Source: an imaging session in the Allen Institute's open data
# Layer 5 neurons in visual cortex differ in how closely their dendrites match the cell body

One neuron in this mouse answered a scene 61 seconds into a film on all 20 showings. On only four of them did the response fill its apical dendrite. Another scene, at the start of the film, drove the same neuron less dependably, yet filled the dendrite 14 times. On average the cell body responded about equally to the two scenes. The dendrite, little more than a tenth of a millimetre away, clearly preferred one.

Most of the neighbours whose dendrites could be followed did not behave this way. Their dendrites carried a roughly scaled copy of the activity in the cell body. The difference could be seen because the imaging planes in this session cut through both the cell bodies of layer 5 neurons and the dendrites rising from them, while the animal watched films and ran almost without pause.

## The cells and the experiment

Layer 5 pyramidal neurons are a main output of the cortex. Each has a long apical dendrite, the trunk, which climbs towards the surface and ends in a tuft that collects input from distant areas. Spikes start near the cell body and travel back up the trunk, where they let in calcium. This returning signal is thought to tell the dendrite that the neuron has fired, and so to influence bursting and the strengthening of synapses.

The mouse, an 11-week-old male, expressed the calcium indicator GCaMP6f in neurons of the Rbp4-Cre line. Anatomical work elsewhere in the cortex shows that this line includes both major classes of layer 5 neuron: those that project within the cortex and striatum, and those that project down to the brainstem (eLife 2024, PMC11469677). The two cannot be told apart here.

Eight planes of primary visual cortex, 400 µm wide and 25 µm apart, were each imaged 9.5 times a second. Three planes, at nominal depths of 335 to 385 µm, held 74 distinct active neurons, a few perhaps seen only as a thick dendrite. Of these, 27 appeared in more than one of the three planes. The four planes above held mostly cross-sections of dendrites, and the deepest plane held almost no usable signal. Activity appears as transients, brief rises in calcium that probably reflect groups of spikes. The median neuron produced 1.5 clear transients a minute.

This was a passive session, with no task. Over 76 minutes the mouse, head-fixed on a running disc, saw 28 clips once each, then an 81-second film 20 times in a row, then 27 more clips. The pictures themselves were not available, so scenes are identified only by their time. The mouse ran for 95% of the session, at a median speed of 42 cm/s, and covered about 1.8 km. Nearly everything below therefore describes the cortex of a running animal.

## The trunk seldom acts alone

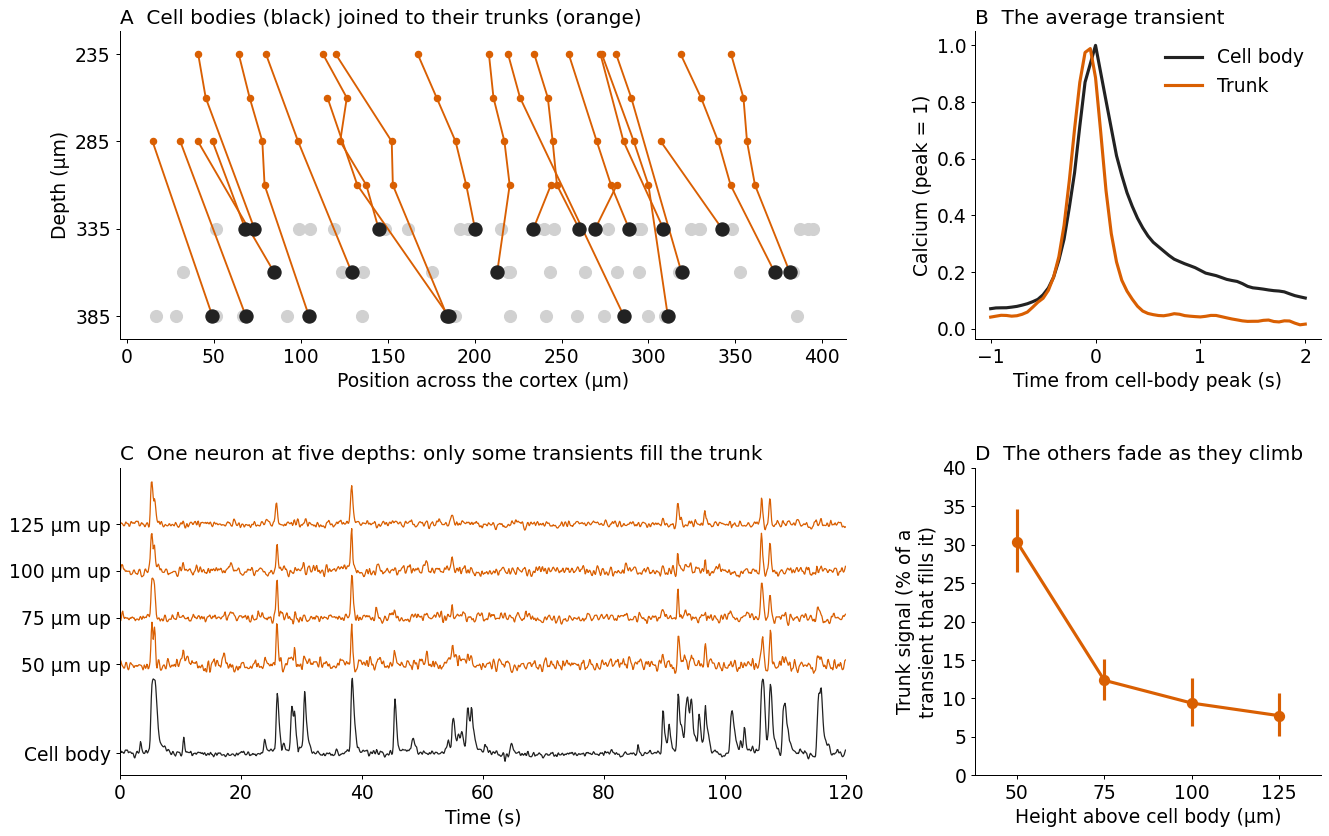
Twenty-three cell bodies could be matched, by shared activity, to 56 cross-sections in the planes above. The matches draw a recognisable anatomy: near-parallel lines, leaning about 21 degrees from the axis of the microscope (panel A, with unmatched cell bodies in grey). None of some 8,000 candidate pairs lying more than 100 µm apart sideways passed the same test. About two thirds of the clearly active profiles in the upper planes thus belonged to neurons already counted below.

Nineteen neurons had a clean view of the trunk 50 to 150 µm above the cell body. Of 1,509 clear trunk transients, 97% coincided with a rise in the cell body, against 11% expected by chance. A single, very active neuron supplied 29 of the 47 exceptions. The trunk's signal was also briefer in 18 of the 19 neurons, lasting a median of 0.38 s at half height against 0.48 s in the cell body (panel B).

The likely explanation is that calcium in this lower stretch of trunk comes mainly from the neuron's own spikes. Its faster rise and fall are expected of a thin compartment that fills and empties quickly, and do not show that the dendrite fired first. The result agrees with earlier imaging in mouse visual cortex, in which almost all dendritic events had a partner in the cell body, while small events in the cell body often faded on the way up (Francioni and colleagues, eLife 2019, PMC6974354). It is partly favoured by selection, since a trunk that was wholly independent of its cell body would never have been matched.

## Some trunks copy the cell body and others gate it

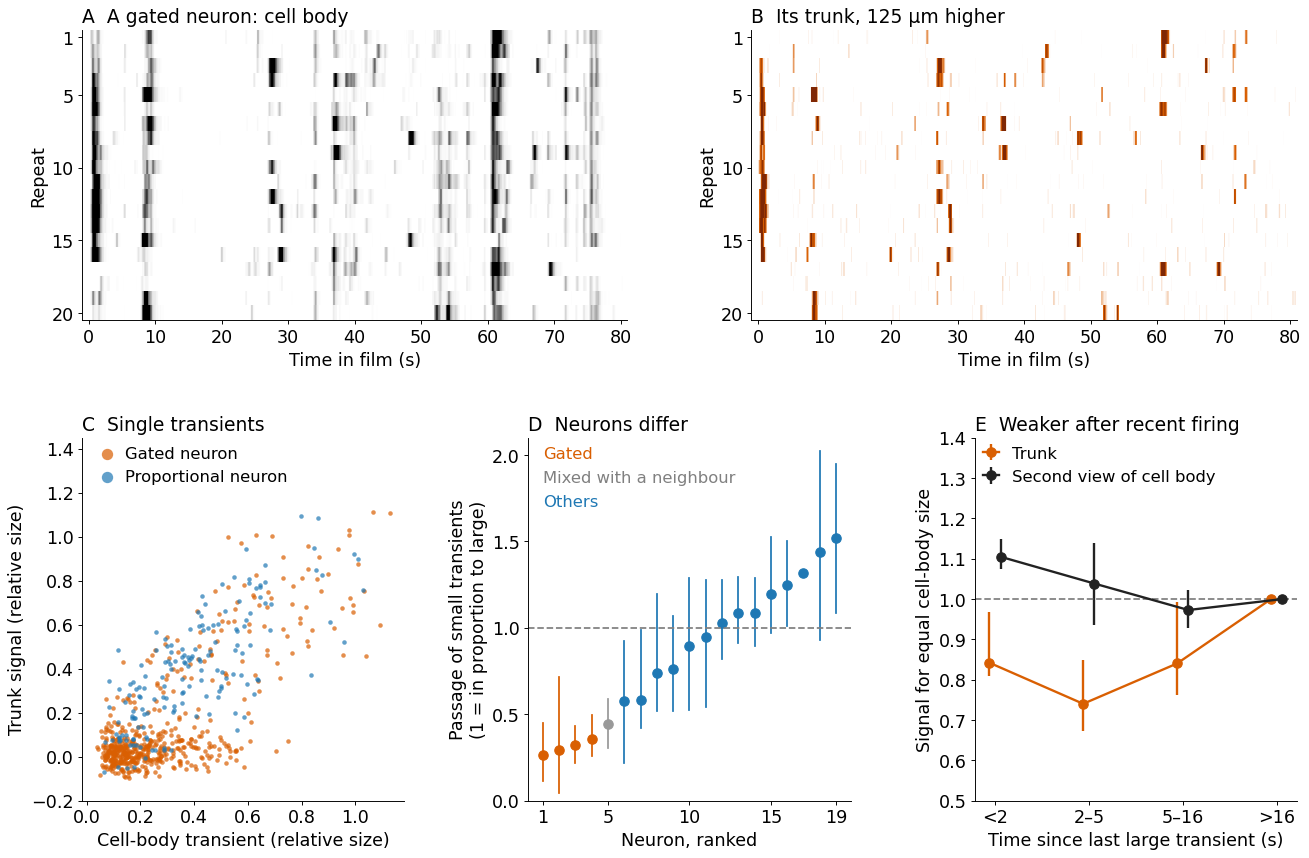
The reverse relation, from cell body to trunk, varied widely between neurons. A faithful trunk should show small transients in the same proportion as large ones. On a scale where 1 means exactly that, 14 neurons had a median of 1.06, with a range of 0.58 to 1.52. Four neurons scored between 0.27 and 0.36 (panel D, with 95% intervals). Their trunks lit up for large transients but gave only about a third of the expected signal for small ones. These four can be called gated, but they are one end of a continuum: counting fainter transients puts as many as seven neurons below 0.5.

The score was stable. Neurons kept their rank between the two halves of the session (rank correlation 0.81) and between different heights on the same trunk (0.91). The differences between neurons were not explained by how far up the trunk was sampled.

In the clearest gated neuron, the one described at the start, the trunk behaved almost as a switch. It was visible at four heights, from 50 to 125 µm above the cell body. Of 702 transients in the cell body, 573 gave no clear signal at any of these heights, 95 appeared at all four, and only 34 at some but not others. Averaging shows that the failures did enter the trunk and then died away. For a similar size in the cell body, they gave 30% of the full trunk signal at 50 µm, 12% at 75 µm and 8% at 125 µm (first figure, panels C and D).

Size was not the whole rule in this neuron (panels A to C above). Among cell-body responses within the same middle range of sizes, 7 of 7 filled the trunk at the opening scene, and 0 of 15 did so at 61 seconds. This is a selected example from one cell, and the mouse usually ran more slowly at the opening. It suggests that the scene, or the animal's reaction to it, can affect whether the dendrite takes part.

Stray light from a neighbouring neuron could imitate a gate, by adding transients that never belonged to the cell. That did explain a fifth apparent case, whose score rose from 0.44 to 1.19 once the neighbour's light was removed. The other four held up. Three were also visible in an adjacent plane at or next to the cell body, and there the small transients appeared in full proportion (0.92 to 1.06). The fourth was an isolated cell body.

Brain slices suggest a mechanism. In layer 5 neurons of mouse visual cortex, a short train of spikes triggers a calcium spike, higher in the dendrite than was imaged here, only above a critical frequency of about 90 Hz (Shai and colleagues, PLoS Computational Biology 2015, PMC4358988). Such excitability varies between visual areas even among neurons of one class (Galloni and colleagues, eLife 2020, PMC7334021). A tight burst and a longer, slower train could therefore give similar signals in the cell body and very different ones in the trunk. The evidence for that reading here is weak: at equal size, steeper rises in the cell body barely predicted larger trunk signals (median correlation 0.08), though imaging at this rate cannot resolve bursts. Inhibition of the trunk is another candidate. The influence could also run downwards, with strong input to the dendrite both filling the trunk and driving the cell body. That gated and proportional neurons are the two projection classes is only a guess.

## After firing, the trunk is relatively weaker for seconds

The trunk's response also depended on what the neuron had just done (panel E above, medians and quartiles). When a transient came 2 to 5 seconds after a large one, the trunk signal was 26% smaller than for an equally large cell-body transient that followed more than 16 seconds without one. The reduction appeared in 14 of the 15 neurons with enough events, gated and proportional alike. At 5 to 16 seconds it was 7 to 16%, depending on how size was measured. Intervals under 2 seconds gave no firm answer.

The effect ran forward in time only, since a large transient in the following 2 to 5 seconds made no difference. It was also absent when two views of the same cell body were compared. Leftover calcium in the cell body exaggerates it: counting only the rise above the preceding level, the reduction at 2 to 5 seconds was 15%. Among transients that rose from a nearly recovered baseline it was 17%, and present in all six neurons that could be tested.

A plausible cause is slow recovery of the dendrite's sodium channels, which would make each returning spike smaller after a bout of firing. Potassium currents or lingering inhibition could do the same, and differences in how the indicator behaves in the two compartments are not excluded. If the effect is electrical, the dendrite is told most forcefully about firing that breaks a silence.

Running speed had no detectable effect on the relation between trunk and cell body (17 neurons, p = 0.3), in line with the findings of Francioni and colleagues. The trunk signal did fall by 30% relative to the cell body over the session, but this may be bleaching or a change of focus. The focus evidently drifted, since the upper view of a cell body typically brightened by 45% relative to the lower view.

## A few dozen neurons mark the moment in the film

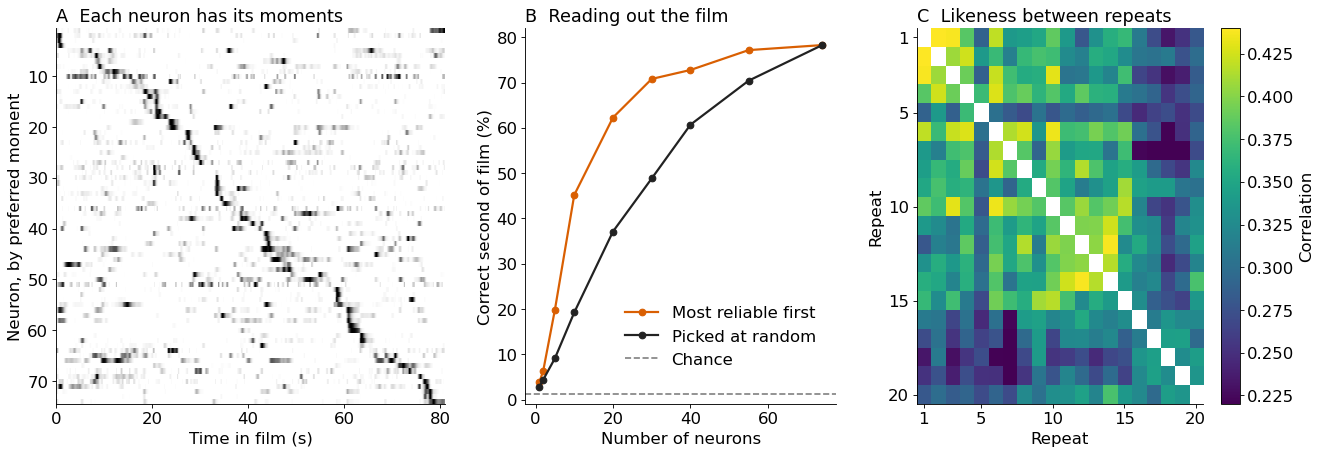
Of the 74 neurons, 73 followed the repeated film more closely than chance allows. The median correlation between a neuron's responses on two showings was 0.29, and 22 neurons exceeded 0.5. Imaging noise holds these values down: among the 34 neurons with the cleanest signals the median was 0.51. Discounting running speed left the median at 0.28, and discounting the glow of the surrounding tissue left it at 0.26.

The typical neuron was highly selective. Its average response stayed above half its peak for a median of only 2.5 of the 81 seconds, and the preferred moments of different neurons covered most of the film (panel A, ordered on half the repeats and showing the other half). Neurons also varied almost independently from one showing to the next, with a median pairwise correlation of 0.005 between their fluctuations.

Together, the 74 neurons identified the exact second of the film on 78% of occasions in a held-out showing, where guessing gives 1.2% (panel B). Ten neurons picked at random reached 19%, twenty reached 37% and forty reached 61%. The ten most reliable reached 45%. The steady gain with numbers is what sparse, independent responses predict, because each added neuron covers moments the others leave blank. The sequence need not be generated by the circuit. Neurons with different visual preferences and high thresholds would produce it simply by waiting for their scenes.

The same population said much less about running. All 74 neurons together predicted 14% of the variance in short-term changes of speed, and twenty predicted about 5%. Movement of the brain may supply some of this, since the population's transients alone predicted about 10%.

## Running goes with a change of pattern more than of amount

Once the mouse was moving, speed hardly altered overall activity. The mean rate was 2.1 transients per neuron per minute at 10 to 30 cm/s and 2.2 above 50 cm/s. It was 23% lower at a standstill, but the mouse stood still for only two minutes in all. With the film's influence set aside, roughly one neuron in eight was more active at higher speed and about as many were less active.

The pattern across neurons was more sensitive. The population identified the correct second 84% of the time when the mouse ran faster than 30 cm/s, and 57% of the time at 5 to 30 cm/s. The fifth repeat, in which the mouse stopped for about 20 seconds, stands out as a dark stripe among its neighbours (panel C). So do the last five repeats, when steady running gave way to stops and starts. Their pattern was both different and less repeatable. Judged only against one another, these five gave the correct second 64% of the time, compared with about 80% for five steady repeats.

Elapsed time mattered too. The population pattern had a correlation of 0.37 between repeats one or two apart and 0.27 between repeats at least 15 apart. Among fast repeats alone, it still fell from 0.39 to 0.34 at separations of ten or more. Difference in speed predicted how unlike two repeats were somewhat better than separation in time did (correlations of 0.71 and 0.54), and each contributed independently.

Fatigue can be only part of the explanation. The mean rate slipped only from 2.4 to 2.2 between the first and last five repeats, and remained above the 2.0 seen with the clips shown once. Of about 300 responses to particular scenes, 20 shrank steadily across repeats, but 8 grew. A strong response on one repeat did not suppress the next.

Responses to individual scenes are known to wax and wane over weeks (Nature Communications 2021, PMC8397750). The faster change here should not be taken for learning. Shifts of gaze or arousal that accompany a change of gait would alter which neurons a scene drives, and the drift of focus may add to it.

## The film moves the mouse

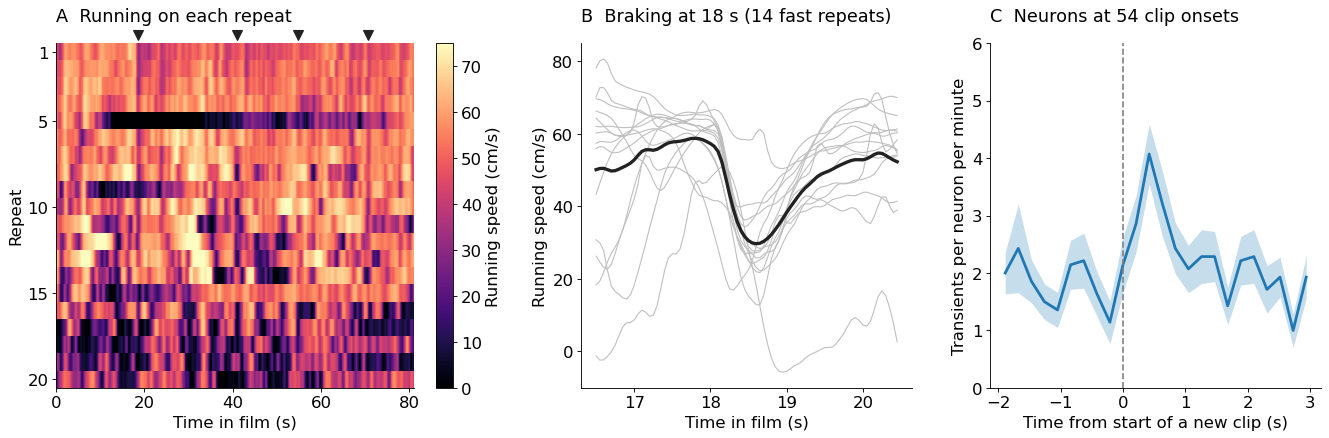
Although nothing was asked of it, the mouse braked at particular moments of the film. At 18 seconds it slowed on all 14 repeats in which it had been running fast, on average from 58 to 31 cm/s within about 0.6 s, and then picked up speed over the next second or so (panel B). The reaction was present on the first showing and did not detectably weaken. Three more moments, near 40, 54 and 70 seconds, brought average drops of 15 to 17 cm/s, also beyond chance (arrowheads in panel A). The mouse sped up at set moments too, for instance by 15 cm/s near 58 seconds.

A handful of neurons responded at the 18-second scene. The surrounding tissue brightened there even on the repeat when the mouse was standing still, which suggests a visual cause. The size of the neurons' response did not reliably predict how hard the mouse braked (rank correlation 0.28, p = 0.33).

A change of picture was not usually enough to cause braking. At the 54 switches to a new clip, speed changed by only −1.5 ± 1.9 cm/s (mean and standard error). The neurons did respond to these switches: their transient rate rose by 60% over the next 0.6 s or so and was back to normal by about one second (panel C). Even this response was sparse, with 2.6 of the 74 neurons active at a typical switch against 1.6 at other times. A new clip probably excites the few neurons that suit it before adaptation and inhibition catch up. Clips followed one another without a gap, so responses to an ending cannot be separated from responses to a beginning.

The braking presumably reflects something specific in those scenes, such as a sudden expansion or a reversal of motion. Some layer 5 neurons project to the superior colliculus, which can arrest movement, but nothing here shows that the recorded cells caused the reaction.

## What this adds up to

In this one mouse, layer 5 gave a sparse account of the film that a few dozen neurons were enough to read well above chance. Within the neurons that could be traced, the lower trunk almost never spoke without the cell body, but it was not always a copy. In most it was relatively weaker for seconds after firing, and in a fifth or more it showed small transients only faintly. If trunk calcium helps decide which synapses change, then neighbouring neurons watching the same film may learn from quite different shares of their own activity. Testing that would take spike recordings, a view of the tuft and knowledge of where each neuron projects.

